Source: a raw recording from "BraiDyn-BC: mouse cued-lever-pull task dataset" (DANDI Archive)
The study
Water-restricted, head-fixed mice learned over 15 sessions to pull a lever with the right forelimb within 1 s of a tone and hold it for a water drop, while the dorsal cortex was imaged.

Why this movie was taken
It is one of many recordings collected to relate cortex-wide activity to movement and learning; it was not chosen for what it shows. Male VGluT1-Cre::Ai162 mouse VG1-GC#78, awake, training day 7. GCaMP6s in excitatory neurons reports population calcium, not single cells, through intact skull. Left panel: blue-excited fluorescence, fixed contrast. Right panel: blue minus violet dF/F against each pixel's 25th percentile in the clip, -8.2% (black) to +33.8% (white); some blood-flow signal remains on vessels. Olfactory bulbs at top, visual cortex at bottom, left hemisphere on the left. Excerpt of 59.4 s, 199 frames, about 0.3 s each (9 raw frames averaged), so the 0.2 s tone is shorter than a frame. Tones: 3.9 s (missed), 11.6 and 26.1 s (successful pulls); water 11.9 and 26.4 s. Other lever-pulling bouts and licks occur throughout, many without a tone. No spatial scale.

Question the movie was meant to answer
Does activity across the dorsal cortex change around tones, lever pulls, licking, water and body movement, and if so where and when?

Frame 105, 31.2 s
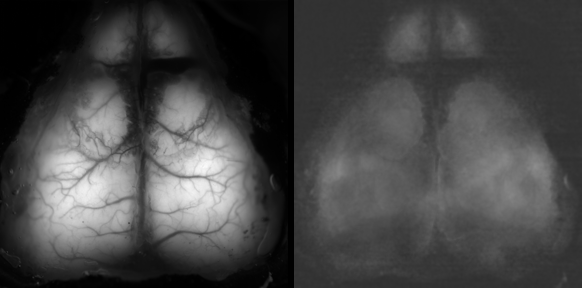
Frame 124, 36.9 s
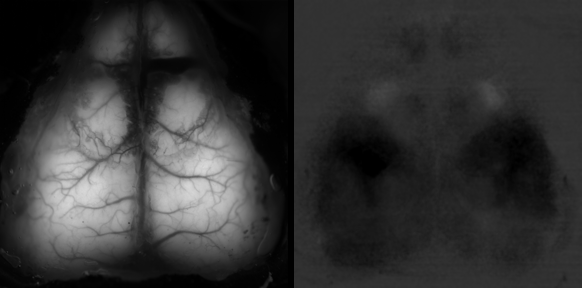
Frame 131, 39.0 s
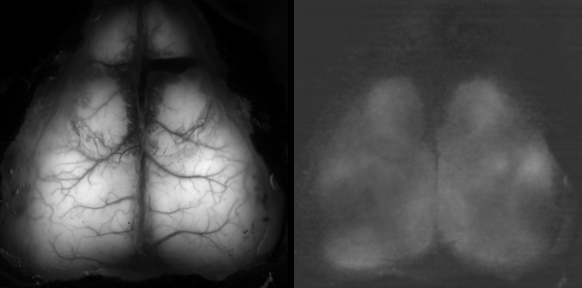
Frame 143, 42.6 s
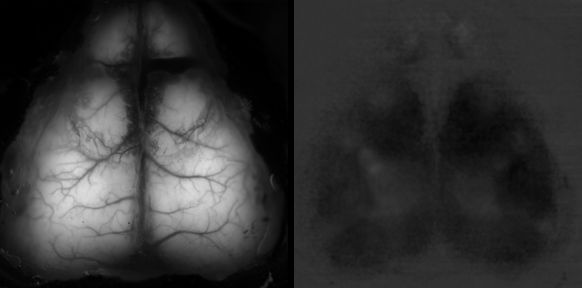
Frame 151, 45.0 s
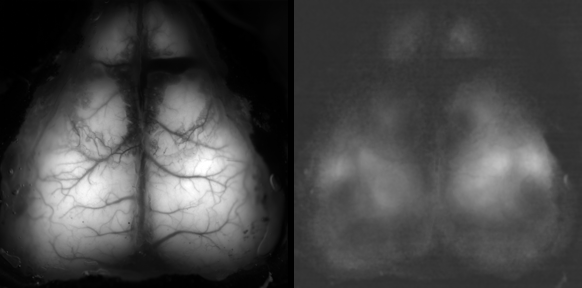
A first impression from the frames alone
Brief frontal activation about 1 s after several lever-pulling bouts end. The notes treat the one-frame bursts (29.4, 49.8 s) and the weaker flickers (36.6, 46.5, 58.8 s) as separate events. Set against the pull times, four fall about 1 s after pulling stops: 28.4 to 29.4, 45.2 to 46.5, 48.9 to 49.8 and 57.8 to 58.8 s. A fifth follows by about 0.5 s (36.1 to 36.6 s). Each comes as the limb map collapses. They could be one kind of off-response: releasing the lever, repositioning the paw, checking for water that did not come, or a whisk after the bout. They would then be neither spontaneous bursts nor early preparation. They occur after rewarded and unrewarded pulls, so reward absence alone is not enough. The bout ending at 32.2 s has no clear counterpart, and 10.2 s comes more than 2 s after a bout, so the lock is imperfect. The timing is from the recorded events; the shared cause is inference.

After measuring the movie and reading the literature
Frontal cortex flashes in pauses between lever pulls
In one minute-long clip of one mouse, brief flashes in the front of the cortex followed 7 of 11 lever-pulling bouts by about a second, but five other clips showed no such timing (7 of 22 flashes against about 9 expected by chance), so a 'pull has ended' signal is not established.

The test this claim most needs, whole sessions at full frame rate with face and paw video, could not be run. The one that could, repetition in five other clips, came out against it.

When this mouse stops pulling, the bright limb area fades over about a second. The first reader saw the front of the cortex flash during five such fades and proposed one kind of off-response.

The flashes are real, 5 of 5. At 29.4 and 49.8 s medial frontal cortex and a lateral, probably whisker, area rise by about 9-18 points of dF/F while the limb area falls; at 36.6, 46.5 and 58.8 s the flashes are smaller. They are in blue fluorescence before subtraction, on both sides, without image shift. Averaging nine raw frames blurs their timing but does not create them.

A clear lateral spot accompanies only two of five. The maps look like two forms by one measure, but two other measures do not favour that split, so whether there are one or more kinds is open. Similar maps accompany pull starts at 30.9 and 54.3 s.

Timing is where the evidence divides. Within the clip, 7 of 10 pause transients fall 0.5-1.5 s after offset where 4.5 are expected; p runs from 0.022 to 0.41 across reasonable choices. Seven of 11 offsets are followed, about 3 expected, including a small flash after the bout that the reader thought unmatched. That favours the reader, though the window came from these same events. In five unseen clips the count is 7 of 22 against 8.8 (p=0.85); in the two from this mouse, 7 of 13 against 5.7 (p=0.32). Mean frontal level after offset is below the shifted average in all six. A lock in half of bouts would be found with power 0.90 on day 3 of this mouse and 0.75-0.80 in two others, but 0.075 on day 15. So a regular off-response is not supported, and a partial or day-specific one is not excluded.

Pauses here last a median of 2.0 s, so flashes occurring in pauses will often lie near 1 s after a pull. The paired map also recurs on day 15 of this mouse, including at a pull start. I therefore prefer activity of the pauses themselves. That a small whisk, face or paw movement drives it is inference; no movement record fine enough was available.

The source paper aligns activity to pull onset and, in the parts read, reports no offset response. The nearest result opened is raised anterior M2 after spontaneous stopping of walking (PMC10120783), averaged and lasting seconds. A brief flash after a forelimb bout would differ, but nothing beyond this one clip shows it.

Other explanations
1) Off-response in this mouse (release, paw return, checking for water), about 15%. For: 7 of 11 offsets; p as low as 0.022 in the clip. Against: same-mouse unseen 7 of 13 against 5.7; three other mice 0 of 9 in the window (0 of 7 with a next pull). Power for a lock in half of bouts: day 3 0.90, day 15 0.075, other mice 0.80, 0.75, 0.375. So a partial or day-specific lock is not excluded.
2) Preparation of the next pull, about 10%. For: maps resemble some pull starts. Against: next pull is usually 1-2 s away; frontal sharpness in the last second before onset is not raised (p=0.93).
3) Two separate kinds (paired whisker-like; anterolateral arc), about 25%, compatible with the best explanation. The split depends on the map measure and intermediates exist.
4) Artefact, under 3%: see checks. The subtraction cannot make it, as blue alone rises in frontal ROIs while limb ROIs fall. Averaging 9 raw frames blurs peak time and shape by up to 0.3 s. Vessel residue near 58.8 s affects that event only.
5) Aberrant synchronous events of GCaMP lines, about 3%: the paper reports none in these mice; 0.3 s frames cannot decide.

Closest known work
Nearest, PMC10120783 (opened, selected passages): wide-field calcium in spontaneous and motorised walking; after spontaneous stopping, anterior M2 activation is raised over 3 s. Same: anterior M2 around the end of self-generated movement. Differs: locomotion, averaged, sustained, not a flash of one or two frames after lever pulling. What would be new, if it held, is a brief flash near 1 s after a forelimb bout; it did not repeat.
PMC9671502 (opened, selected passages): wide-field imaging before self-initiated lever pulls and isolated paw movements; no offset burst in the passages read.
PMC13326863 (opened, selected passages): brief spontaneous whisks of a few hundred ms with whole-body twitches, represented in auditory cortex. Differs: area and cellular scale.
PMC5196025 (abstract only): whisker motor cortex at whisking initiation; a lead only.
PMC12307678 (opened): the source.

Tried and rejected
Needed but impossible here: whole-session alignment at full frame rate; paw, face and whisker video; fine load-sensor trace. A reward split was not run: only two rewarded bouts in the clip.
Run: offset-aligned level, rise and sharpness with circular shifts: no post-offset rise in level; in four other movies sharpness is raised at 0-0.5 s in some (p<0.02 in 4), probably activity of short pulls not yet decayed (inference). Within-gap null at three thresholds and 24 choices of ROI, clock and window: clip p=0.022-0.41, unseen five p=0.35-0.998, same-mouse unseen p=0.09-0.96. Planted flashes after every eligible offset are found in all six movies; after half of them power is 0.6 main, 0.9 day 3, 0.075 day 15, 0.8, 0.75 and 0.375 other mice. My earlier two-map claim failed two of three map measures and is withdrawn as a firm result. Motion and subtraction rejected. Limits: hand-placed ROIs, rounded event times, 0.3 s bins, 12-17 bouts a movie, clip selected before testing.

